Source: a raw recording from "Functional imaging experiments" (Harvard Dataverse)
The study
27 tethered flies were imaged by two-photon microscopy, each with one mushroom body output neuron type labelled (MBON03, MBON04 or MBON22). Each had five 5-minute trials: alone, before, during, and 1 h and 2 h after a second fly entered. Housing (single or group) is inferred from file labels.

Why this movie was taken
It is epoch 1, the alone control, 10 min after mounting, of a head-fixed adult female, single-housed (inferred), on an air-supported ball. Neurites of MBON04 (MBON-beta'2mp-bilateral) express GCaMP6s and tdTomato. Three panels show one field in a single plane: top, GCaMP6s (green, calcium); middle, GCaMP6s dF/F, black (0 or less) through purple and orange to pale yellow (1.5 or more), F0 being each pixel's 20th percentile, with dim pixels damped; bottom, tdTomato (magenta, calcium-insensitive). 0.311 µm/pixel; orientation unknown. 300 frames, 1.00 s apart, 0 to 300.6 s from scan start, each the mean of 8 raw frames; aligned on tdTomato and smoothed. There is no timed stimulus and walking is not shown. Focal drift, deformation and bleaching are uncorrected, so changes shared with tdTomato may not be calcium. The authors excluded the first minute because laser-scanning onset appeared to affect fluorescence.

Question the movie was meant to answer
What is the calcium signal in MBON04 neurites while the fly is alone, and does it vary over time or across the field?

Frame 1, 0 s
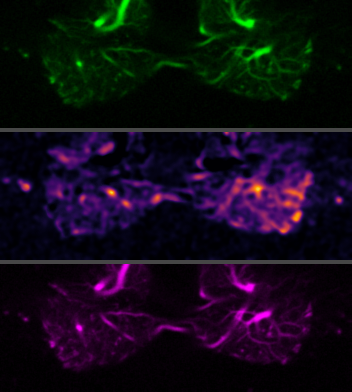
MBON04 is a mushroom body output neuron that carries signals out of the β'2mp compartment. From other work, there is one such cell per hemisphere, with sparse dendrites in β'2mp and dense axons to both sides of the brain, and it is thought to release glutamate [PMC4273437]. Such neurons pool input from many cholinergic Kenyon cells, at synapses that dopamine neurons adjust with experience. The arbors here form two fans of fine branches either side of the midline, fed by thick neurites and joined by a thin crossing process. Branches this dense may well include axon terminals of both cells, but a single plane cannot tell dendrites from terminals with certainty.

GCaMP6s brightens when calcium enters during synaptic drive or spiking, while tdTomato shows the neurites regardless of calcium. With no timed stimulus, the recording probes ongoing activity in a fly alone on its ball, a reference for later trials with a companion.

At scan onset, calcium appears unevenly elevated. dF/F is strongest in one fan, especially at a central branch and along its lateral edge; the other fan is weaker and patchy, and part of a thick neurite is at or below baseline. That could mean local differences in calcium, but slight focus differences could mimic it, since F0 is set per pixel. Laser onset may also raise the signal, so this first state is not yet a resting level.

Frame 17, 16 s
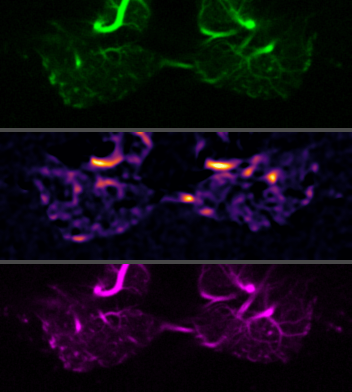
Calcium in the MBON04 arbors probably eased down over the first 13 s, without a discrete burst. GCaMP6s dF/F fades smoothly in both fans, most clearly in the one that began higher, which still keeps a faint, diffuse excess, while tdTomato changes much less. Waning Kenyon-cell drive or recovery from a response to laser onset could explain this; GCaMP bleaching or slow focal drift could contribute.

Between 13 and 16 s the brain itself probably shifted in depth. The intense signals that appear in the hooked thick neurites and crossing process coincide with new neurite segments in tdTomato, while other branches disappear. A calcium rise would not redraw the calcium-insensitive marker, so these hotspots are not evidence of spiking. The fly may have moved, but its behaviour is not shown. The sharp branch signals at scan onset may likewise partly reflect focus, making the diffuse fan signal the safer guide to activity.

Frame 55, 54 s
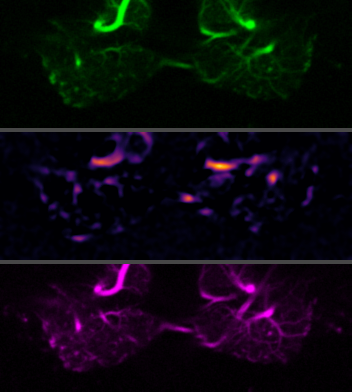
MBON04 had an abrupt calcium rise in both fans at about 22 s, then settled to its lowest level so far. The earlier decline had run down by 20 s. Within about 2 s the diffuse GCaMP6s signal between the branches then jumped together on both sides and in the small outlying neurites, stronger in the fan that began higher. tdTomato kept nearly the same branches and brightness across the jump, so focus is a poor explanation. The signal sagged slowly for some 20 s and then fell within about 4 s, reaching near baseline at 48 s.

A sudden shared onset and a delayed, steeper end suggest that Kenyon-cell drive or spiking switched on, was sustained weakly and then stopped. GCaMP bleaching or recovery from laser onset could add to the slow sag, but neither would produce an abrupt increase. Because this lies in the minute the authors excluded, whether scanning itself helped trigger it is uncertain.

The hotspots in the thick neurites weakened by 22 s and returned at 48 to 54 s in the same places, when the brain again lay near its 16 s depth. This supports reversible tissue movement, perhaps from the fly's own movements, rather than repeated local calcium events.

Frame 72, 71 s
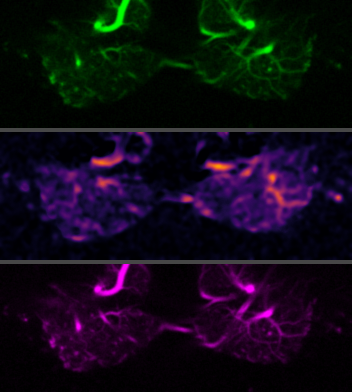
MBON04 calcium rose in both fans, faster and more strongly on one side. Both stayed near baseline until 66 s. tdTomato shows a brief depth displacement at 67 s, and by 68 s, with the brain back near its usual depth, a diffuse GCaMP6s dF/F signal filled the fan that had been more active at scan onset. The opposite fan had also begun to rise, to about half of its eventual peak, although it had started below its F0 and so looked nearly dark. By 71 to 72 s both were raised, and a branching neurite in the stronger fan stood out. tdTomato already showed that branch at 54 s and has hardly changed, so focus is an unlikely cause. This is the first event after the excluded first minute.

A rise over several seconds suggests a sustained increase in synaptic drive or spiking, probably from Kenyon cells, perhaps tied to movement or internal state, since the displacement came just before it. The slower build-up on one side may mean that the two sides receive different input. Two cells contribute to the type, one per hemisphere, so the fans need not be driven identically. The thick-neurite hotspots merely returned to about their 54 s strength, so they add little.

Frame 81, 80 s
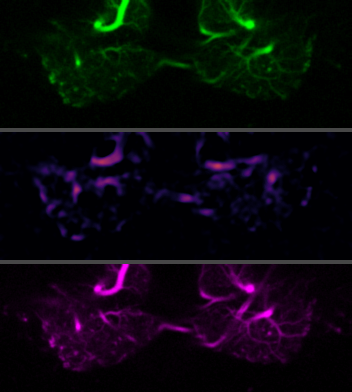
The calcium event in MBON04 ended in both fans together. After the peak at 71 to 72 s, the diffuse GCaMP6s dF/F eased, remained in both fans to about 77 s, weaker on the side that had risen more slowly, and then fell to near baseline within about 3 s, by 80 s. tdTomato still shows the bright branching neurite of the stronger fan essentially unchanged, so calcium probably fell within it. The event lasted about 12 s. A partial plateau followed by a faster fall suggests that Kenyon-cell drive or spiking was held up for several seconds and then dropped, with the last seconds probably set partly by GCaMP6s clearance.

The hotspots in the thick neurites and crossing process behaved differently, dimming at 72 s and brightening again at 78 s as the fans faded, which fits small depth shifts. Because they were also bright at 71 s, focus probably sharpened some of the weaker fan's branches then. The stronger response on one side remains, perhaps from unequal input or from sampling different parts of the arbor, but the shared ending argues that both sides follow a common drive.

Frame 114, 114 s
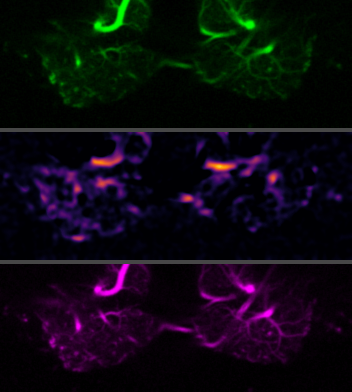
MBON04 had a second calcium event, again strongest in the fan that responded more in the first. GCaMP6s dF/F was near baseline at 85 s. tdTomato shows the brain displaced in depth at 86 to 87 s, and by 88 s, back near the usual plane, diffuse signal filled both fans, about half as strong on the weaker side, and a looping branch stood out in the stronger one. The two sides rose within the same second or two, so there is no sign of a lag this time. Both eased by 97 to 98 s, partly recovered by 103 s and were near baseline by 109 s. About 20 s of raised calcium with a dip suggests repeated bouts of Kenyon-cell drive or spiking. Its recurrence without a timed stimulus suggests that activity fluctuates spontaneously or with unseen behaviour; both events so far began just after the brain moved.

The thick-neurite hotspots were weak during most of this rise, so the diffuse signal in the weaker fan is hard to blame on focus.

By 114 s the hotspots had intensified and the weaker fan had become patchy, largely repeating the 80 s pattern. I still favour a small depth shift, though tdTomato changes too little to exclude some local calcium.

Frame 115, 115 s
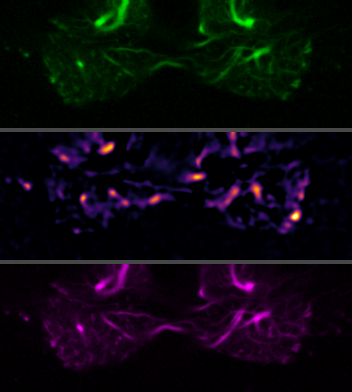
The brain moved abruptly in depth, bringing a different set of MBON04 neurites into the plane within about 1 s. tdTomato shows the looping branch of the previously leading fan disappearing, the hooked neurite opposite resolving into two limbs, and long fine neurites appearing from the fans toward the midline, alongside an arched crossing process. These probably belong to the bundle linking the two sides in this bilateral neuron type.

Most new GCaMP6s dF/F hotspots lie on neurites that tdTomato also newly shows or sharpens. Because each pixel's F0 reflects the plane usually sampled there, a neurite that rarely enters it would look like a calcium rise. The tissue between branches stays near baseline in both fans, unlike during the two diffuse events, so nothing here points to a third bout of activity, though a small calcium change could be hidden. A shift this fast fits a body or head movement better than slow drift, but the fly's behaviour is not shown.

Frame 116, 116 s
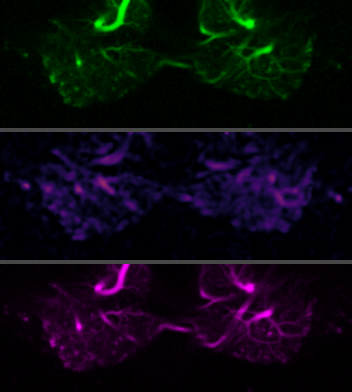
The brain sprang back toward its usual depth within about 1 s, and both MBON04 fans now show a weak, widespread calcium signal. tdTomato shows the looping branch of the previously leading fan again, the opposite thick neurite rejoined into a single hook and the crossing process straightened. The intense GCaMP6s dF/F hotspots vanished along with the displaced neurites, which strengthens the case that they came from movement. So quick a reversal fits a brief body or head movement, though none is shown.

The low dF/F now spread between branches is more interesting, because it was near baseline in both fans at 115 s. It is weaker than in the earlier events but more even across the two sides, as expected if input or spiking rose throughout the bilateral arbor, perhaps along with the movement. The plane changed at the same moment and tdTomato also brightened in many branches, so incomplete refocusing could contribute. A third calcium event is therefore possible, but one frame cannot establish it.

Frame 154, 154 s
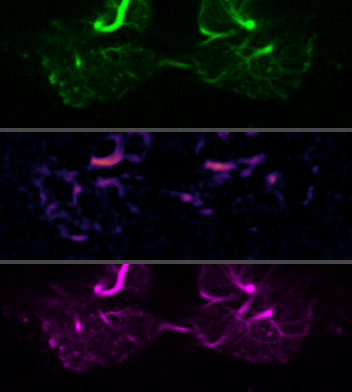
MBON04 had a third calcium event, now better supported than the single frame at 116 s allowed. Diffuse GCaMP6s dF/F stayed raised in both fans from 116 s to about 126 s, again roughly half as strong on the weaker side, was fading at 129 s and reached near baseline by 133 to 135 s. tdTomato shows nearly the same branches at 129 and 154 s, yet the signal between them is gone at 154 s, so imperfect refocusing is a poor explanation. Sustained synaptic drive, probably from Kenyon cells, could have kept calcium raised for about 10 s before it waned over the next several. Like the two before it, the event began at an abrupt displacement of the brain.

At 122 s the usual leading fan brightened along its lateral edge and a central branch. The same sites reappear at 148 to 150 s without the diffuse signal, during another large displacement, so focus adds to that pattern. That displacement brought no calcium event, so movement of the brain does not by itself produce the diffuse signal. The thick-neurite hotspots were strongest from about 137 to 146 s, after the fans had quieted, and partly returned at 154 s, which again fits small depth shifts better than firing.

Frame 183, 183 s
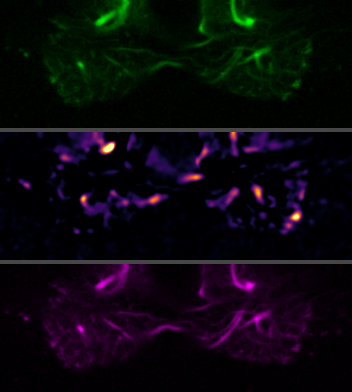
MBON04 probably stayed near its resting calcium level for most of this interval while the brain moved repeatedly in depth. From 154 to 182 s, GCaMP6s relative to tdTomato stayed low in both fans, with only a weak patchy signal in one at 154 and 164 s, so I see no fourth diffuse event in that time.

Two sets of hotspots alternated instead. The hooked neurite's curved base lit up at 154 and 164 s, when tdTomato was also stronger there; around 158, 170 and 180 s other neurites stood out. This covariation strengthens the movement explanation that I left open at 114 s. The excursions came about every 10 to 12 s, so a repeated body movement is possible, though a few cycles do not establish a rhythm. None of these three was followed at once by calcium spreading through the fans.

By 183 s the brain had moved farther in the same direction. tdTomato again shows two limbs in the hook, an arched crossing process and fine neurites toward the midline, much as at 115 s. The intense dF/F follows this displaced anatomy and is poor evidence for firing. Even so, GCaMP6s rose slightly relative to tdTomato in both fans, more than in the similar plane at 180 s, so a calcium rise may just have begun.

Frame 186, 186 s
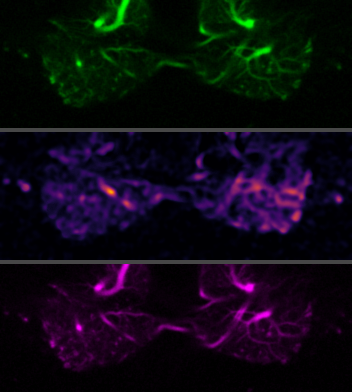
MBON04 began a fourth calcium event just as the brain returned to its usual depth. By 184 s tdTomato shows the looping branch, single hook and straightened crossing process again, and the displaced-neurite hotspots have faded, while GCaMP6s has risen steeply in both fans. The usual leading fan already looks filled with diffuse dF/F; the opposite fan looks fainter and patchy because its response is smaller and its branches are not yet fully in focus, but relative to tdTomato it has covered a similar share of its own rise. Both reach their first peak by 186 s. Because tdTomato barely changes from 184 s onward, this later growth probably reflects rising calcium.

Kenyon-cell drive or spiking shared by both arbors, unequal in strength but not clearly in timing, would explain it.

As at 67, 86 and 115 s, widespread calcium appears within about a second or two of an abrupt displacement. Input linked to movement or arousal may therefore drive MBON04. In other work, several dopamine neuron types of the mushroom body are active with bouts of walking, as are most brain regions [PMC10168698]. Here the fly's behaviour was not recorded, and the displacements at 149, 158, 170 and 180 s had no such sequel, so the link is not obligatory.

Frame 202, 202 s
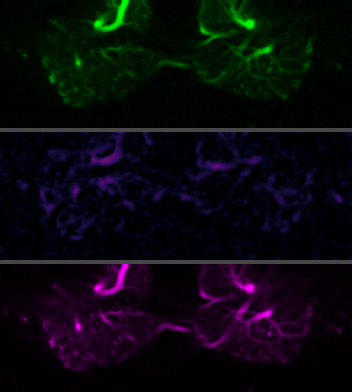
MBON04's fourth calcium event came in two waves, then ended. GCaMP6s dF/F dipped in both fans by 189 s, rebuilt through 191 s to another high at 193 to 197 s, fell sharply by 199 s and was near baseline by 202 s. tdTomato keeps nearly the same branches through 199 s, so the dip, recovery and fall probably reflect calcium. A fall within about 3 s is compatible with GCaMP6s clearance after Kenyon-cell drive or spiking drops, so the roughly 16 s event looks like repeated bouts of input rather than one steady bout, much like the second event with its dip at 97 s.

The fans, including a central branch in the weaker one, rose and fell together. That favours shared input or spiking across the bilateral arbor, with unequal strength between sides. No depth displacement accompanied the second wave, so a renewed rise does not require one. By 202 s the hook's curved base has weakly reappeared, suggesting a small depth shift that may exaggerate the last loss of branch signal, but the decline began before it.

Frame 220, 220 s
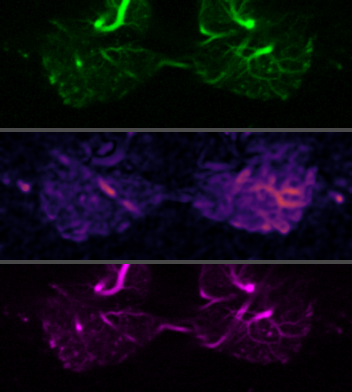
MBON04 began a fifth calcium event in both fans, in two waves. Both were near baseline at 211 s. The brain was strongly displaced at 212 to 213 s, into the plane seen at 115 and 183 s, and as it returned GCaMP6s climbed in both fans, to a first peak at 216 s; at 214 s the signal looked patchy and confined mainly to the usual leading fan because the other response was weaker. It dipped at 218 s and then rose higher, so that by 220 s diffuse signal filled both, still stronger on the leading side. tdTomato shows nearly the same anatomy at 202 and 220 s, including an oblique branch in the weaker fan that brightens only in GCaMP6s, so this is probably calcium. Repeated Kenyon-cell drive or spiking, shared but unequal, would fit.

Small outlying neurites beside both fans brightened most, the crossing process brightened moderately relative to tdTomato, and the thick neurites changed little. Calcium may enter mainly in fine processes, whose small volume favours larger concentration changes.

The hotspots at 208 s, mostly in the thick neurites, reflect a depth shift in the opposite direction, which brought no activity. The displacement at 212 s, by contrast, was followed within about a second by calcium, strengthening the link I suggested at 186 s.

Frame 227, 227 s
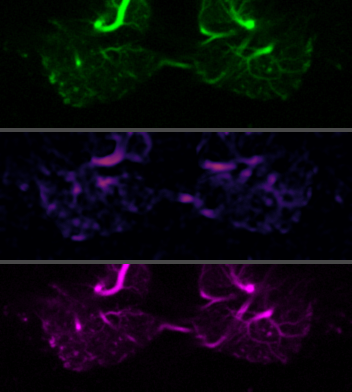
MBON04's fifth calcium event ended after about 14 s, with both fans falling together. From the peak at 220 to 221 s, GCaMP6s declined steadily in each; at 223 s the usual leading fan was still bright but more branch-shaped, while the smaller diffuse signal opposite was already close to the limit of detection and so seemed to vanish first. As a share of their peaks, both had lost about half by 225 s, and both were near baseline by 226 to 227 s. tdTomato keeps nearly the same branches throughout, so the fall probably reflects calcium clearance after Kenyon-cell drive or spiking dropped. The small outlying neurites dimmed with the event although tdTomato still shows them, which supports their sharing its calcium signal.

A common time course at different amplitudes again suggests one drive reaching both sides unequally, rather than separate bouts. A slight depth shift probably exaggerated the asymmetry at 223 s.

As the fans quieted, hotspots returned in the hook, the opposite thick neurite and the crossing process. This again fits movement, though local calcium cannot be excluded.

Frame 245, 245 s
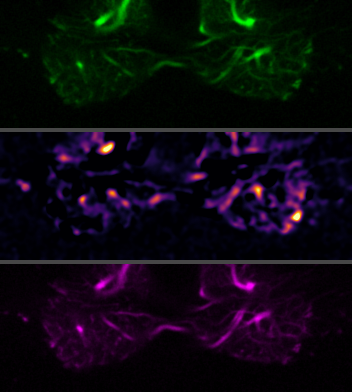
MBON04 had a brief calcium rise and then a full sixth event, which was in progress when the brain moved. After quiet at 230 to 236 s, apart from signal along the branches and lateral edge of the usual leading fan, diffuse GCaMP6s rose in both fans at 237 to 238 s, mostly on that side, and fell again by 240 s: a bout of about 3 s, the shortest seen so far. At 241 s the brain was strongly displaced for about a second. GCaMP6s then rose in both fans at 242 s and by 243 s, back at the usual depth, diffuse signal filled them, as strongly as in several earlier events. A short burst and then a longer bout of Kenyon-cell drive or spiking could explain this.

By 245 s the brain had moved again into the displaced plane: tdTomato shows a two-limbed hook, an arched crossing process and fine neurites toward the midline. The intense dF/F follows these neurites and much of the tissue between them looks dark. Even so, GCaMP6s relative to tdTomato stays high across both fans, so calcium was probably still raised but partly hidden by the change of plane. The displacement at 241 s came just before the event; that at 245 s fell within it.

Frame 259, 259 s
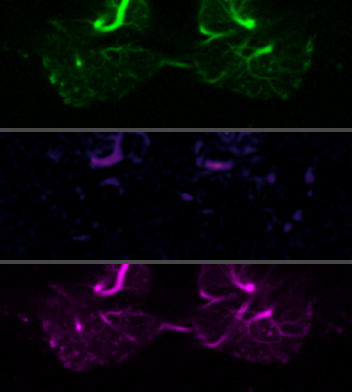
MBON04's sixth calcium event continued through the depth shift and then ended, lasting about 12 s in all. Relative to tdTomato, GCaMP6s stayed high in both fans through 248 s while the brain was only part of the way back to its usual depth, and diffuse dF/F filled the usual leading fan at 247 s. The weaker fan then fell to about half by 250 s and was near baseline by 252 s, whereas the leading fan kept a weaker diffuse signal through 250 to 252 s, dwindled by 254 s and was quiet by 257 s. tdTomato shows nearly the same branches at 252 and 259 s, so the loss probably reflects calcium falling as Kenyon-cell drive or spiking waned.

The event was shared at its peak, with the weaker side about half as strong, as in earlier ones; only its tail was one-sided. Input may have ended later on that side, or the weaker response may simply have dropped below detection sooner.

With both fans quiet, hotspots still switched from the displaced-plane sites at 257 s to the hook and opposite thick neurite at 259 s, which again fits small tissue movements continuing independently of diffuse activity.

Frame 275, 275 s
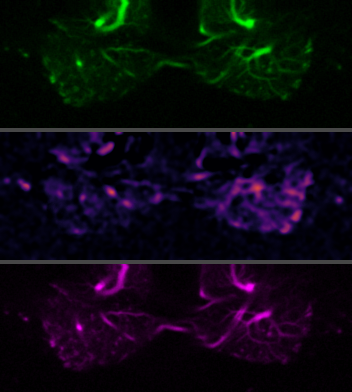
MBON04 began a seventh calcium event, rising quickly in both fans and again more strongly in the usual leading one. The tissue between branches stayed near baseline through 272 s. At 273 s the brain was abruptly and strongly displaced in depth, and over the next 2 s, as it began to return, diffuse GCaMP6s dF/F filled the leading fan and a fainter, patchier signal appeared opposite.

The state at 264 s serves as a useful control: tdTomato and the hotspot pattern put the brain at nearly the same depth as at 275 s, yet both fans were then quiet. Focus therefore probably explains part of the signal in the central branch and lateral edge, which were already bright at 264 s, but not the new diffuse signal. The small outlying neurites also brightened, as in the fifth event, though they had not at 264 s. A rapid increase in synaptic drive, probably from Kenyon cells, or in spiking would fit. Both sides had risen by 274 s, so no lag is apparent.

This event thus joins those that start within about a second of a displacement. The earlier shift at 264 to 267 s brought no diffuse response, so a change in depth alone does not reliably accompany activation.

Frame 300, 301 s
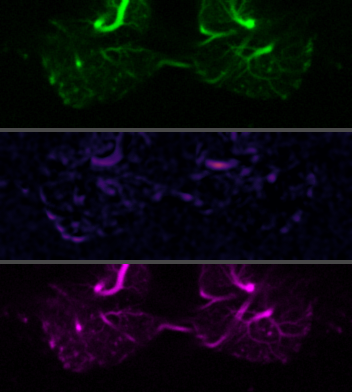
MBON04's seventh calcium event came in two waves, and both fans ended the alone trial nearly quiet. Diffuse GCaMP6s dF/F spanned both fans through 279 s, still stronger in the usual leading one, then weakened to a low at about 281 to 283 s as the brain was displaced again. From 285 to 289 s GCaMP6s rose a second time relative to tdTomato, in both fans, the crossing process and the small outlying neurites, to a level close to the first peak. The displaced plane concentrated this signal along the leading fan's branches and lateral edge and left the opposite fan dark between branches, so it looked more one-sided than it probably was. It faded through 290 to 295 s, and by 301 s only a weak residue and focus-linked signal remained. A second bout of Kenyon-cell drive or spiking would explain the renewed rise.

Across the trial, MBON04 thus shows intermittent calcium rises, mostly 12 to 20 s long and often in two waves, without a companion or timed stimulus, shared by both fans but unequally. After the first minute, each of these began within about a second or two of a displacement of the brain, although similar displacements also occurred without one. Walking or other body movement is a plausible link, but none was recorded.

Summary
MBON04 is a bilateral mushroom body output neuron type. From other work, there is one cell per hemisphere, with sparse dendrites in β'2mp and dense axons to both sides [PMC4273437], and such neurons pool Kenyon-cell input through synapses that dopamine adjusts. Its calcium began unevenly raised and ran down by 20 s, then jumped in both fans at 22 s and fell to its lowest level by 48 s; laser onset and a partly displaced plane make this first minute unreliable. GCaMP6s then showed intermittent diffuse rises in both fans: about 68–80 s, 88–107 s, 116–131 s, 183–200 s, 213–226 s, a brief one at 237–239 s, 242–254 s, and 274–291 s, several of them in two waves. Sustained or repeated Kenyon-cell drive or spiking probably caused them, but input was not recorded. One fan usually responded about twice as strongly, yet both rose and fell nearly together. Between events both returned near baseline, with a long quiet period at about 134–182 s. The brain also shifted in depth, strongly at 115, 149, 183, 212, 241, 245, 273 and 283–287 s. Hotspots then followed newly exposed neurites, so they are poor evidence of firing.

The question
The movie answers this partly. Calcium in MBON04 varies over time while the fly is alone: low periods are interrupted by diffuse rises, mostly lasting about 12–20 s. The best evidence is that GCaMP6s relative to tdTomato changes while the anatomy stays matched, as in the rise at 22 s, the waves at 189–199 s and the rise and fall at 218–226 s. It also varies across the field, because both fans take part but one responds more, as at 72, 88 and 221 s. There is no consistent lag between sides; only the 68 s event built up more slowly in the weaker fan. Whether the difference is true asymmetry or unequal sampling by the plane is unresolved. Isolated hotspots, as at 149 or 180 s, cannot be read as calcium. One fly, with no recorded walking, reveals neither cause nor typicality.

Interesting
1. The same fan responds more strongly in every clear event, and did so in this fly's next two trials, imaged in nearly the same plane. The two sides may receive unequal input or have unequal synaptic weights. Confidence is high for the difference in this plane, low for its cause. Volumetric imaging with GCaMP6s/tdTomato ratios in several flies, including remounted ones, would test it.

2. Diffuse calcium rises more clearly in fine processes than in thick neurites, with the crossing process intermediate, notably at 220 s. Calcium may enter mainly at fine dendrites or axon terminals, or their small volume may favour larger concentration changes. Confidence is low to moderate, since focus contaminates the thick neurites. Labelling presynaptic sites, with patch recording during calcium imaging and Kenyon-cell silencing, would help.

3. All seven longer events after the first minute began within about 1–2 s of a depth displacement (67, 86–87, 115, 183, 212, 241 and 273 s), more often than chance would give, and the same tendency appears in the trial before the companion entered. A body, proboscis or gut movement may accompany activation; in other work, several mushroom body dopamine neuron types are active with walking [PMC10168698]. The link is not obligatory: displacements at 149, 158, 170, 180 and 265 s had no such sequel, and second waves at 190 and 219 s needed none. Confidence is moderate to high for the coincidence, low for its cause. Synchronized behavioural video with fast volumetric imaging would test it.

